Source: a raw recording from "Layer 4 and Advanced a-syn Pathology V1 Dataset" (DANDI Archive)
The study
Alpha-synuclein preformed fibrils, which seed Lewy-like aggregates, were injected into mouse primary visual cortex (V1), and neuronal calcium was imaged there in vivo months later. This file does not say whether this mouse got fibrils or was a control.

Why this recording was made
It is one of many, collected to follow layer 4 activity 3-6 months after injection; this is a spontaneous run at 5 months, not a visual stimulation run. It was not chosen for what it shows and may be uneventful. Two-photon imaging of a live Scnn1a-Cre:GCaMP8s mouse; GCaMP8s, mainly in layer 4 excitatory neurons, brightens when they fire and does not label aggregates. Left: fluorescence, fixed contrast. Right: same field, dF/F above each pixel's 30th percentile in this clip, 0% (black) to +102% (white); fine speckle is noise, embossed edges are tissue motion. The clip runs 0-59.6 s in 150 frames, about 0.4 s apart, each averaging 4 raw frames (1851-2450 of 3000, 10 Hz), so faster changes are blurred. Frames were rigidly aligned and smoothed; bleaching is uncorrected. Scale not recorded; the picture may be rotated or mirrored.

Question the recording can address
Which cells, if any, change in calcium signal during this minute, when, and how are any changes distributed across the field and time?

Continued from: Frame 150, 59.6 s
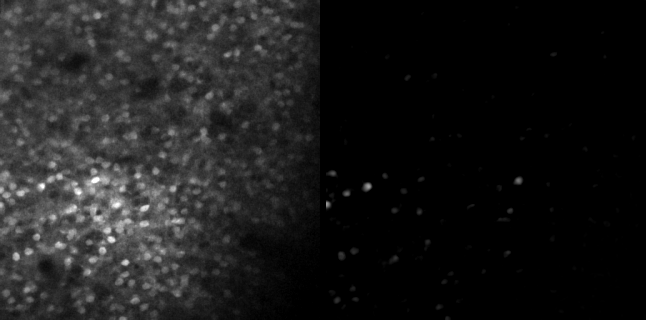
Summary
Excitatory neurons of visual cortex, mainly in layer 4, integrate thalamic and recurrent input under local inhibition. When one fires, calcium enters, binds GCaMP8s and brightens the cell until it is cleared. Over this minute a small, changing subset of the labelled neurons was active, on average about 11 and at most 27 somata more than 40% above baseline at once, without a convincing collective burst. More than half of these episodes lasted under a second; about a tenth lasted four seconds or more, probably through repeated firing. Activity moved between the dense patch and the sparser side: a compact sparse-side group lit up at 26.4-27.2 s, low-patch neighbours exchanged activity from 28.8 to 41.6 s, separate cells rose together at 45.2-46.0 s, and three neighbours at the patch's outer end rose in turn at 56.4-58.4 s. Diffuse glows near 15.6-16.0, 19.2, 24.8, 39.2, 44.4, 47.2-48.4 and 49.6 s may include shared neuropil activity, but several accompanied movement, and focus changes cannot be excluded. Around 13.2, 42.4-43.2 and 58.8-59.6 s the whole field lost about 15-22% of its light almost evenly while staying sharp, which fits an optical loss better than silencing; the dips at 40.8 and 56.4 s were probably movement.

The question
The movie answers this partly. Many individual cells clearly change calcium signal. The best cases are whole somata that hold through optical changes: the patch-margin pair at 21.6-22.8 s, the two separated cells at 28.8-30.4 s, and the cell on the patch's dim-corner side at 41.6-44.4 s. Changes are scattered in space and spread throughout the minute, with some loose clusters (17.6-18.0, 24.4-25.6, 26.4-27.2, 45.2-46.0 s) but no travelling wave. Comparing 19.2, 27.6 and 46.4 s shows mostly different sets with a few repeat members. Small field-wide calcium changes are not resolved, because light loss, movement and focus confound them. Spike counts, synchrony finer than 0.4 s and any effect of alpha-synuclein cannot be read here.

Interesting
1. Three separated neurons (patch's outer side, inside the patch, beyond its far margin) jump together at 17.6 s and again at 58.4 s, and the first two also rise together at 14.4 s. They could belong to one ensemble or share tuning. The repeats are clear, but each follows a movement or light disturbance and the focal pattern is similar at all three times, so a returning focal plane could help reveal them. Correlate their traces across all 3000 frames at matched focus, then compare visual tuning.

2. Neighbours sometimes become active in turn (low patch, 32.4-41.6 s; outer end, 56.4-58.4 s). Local excitation or staggered input could produce this. I am confident of the sequences, but not of coupling: across the clip, nearby cells followed one another within 2 s little more often than when cell positions were shuffled (85 against 76 ± 9). Test the full recording, then stimulate single cells optically while imaging neighbours.

3. The three even losses of light each follow several seconds of blur or tissue shift, and swings of 10-20% also occur in other recordings from this mouse and from another animal. Movement affecting light delivery or collection is the likeliest cause; blood absorption may add, but calcium-insensitive label in mouse V1 changed by only about 1% on average at running onset (PMC12119086). The dimming is clear; its cause is not. Record pupil and running, add a calcium-independent fluorophore, and track axial motion.

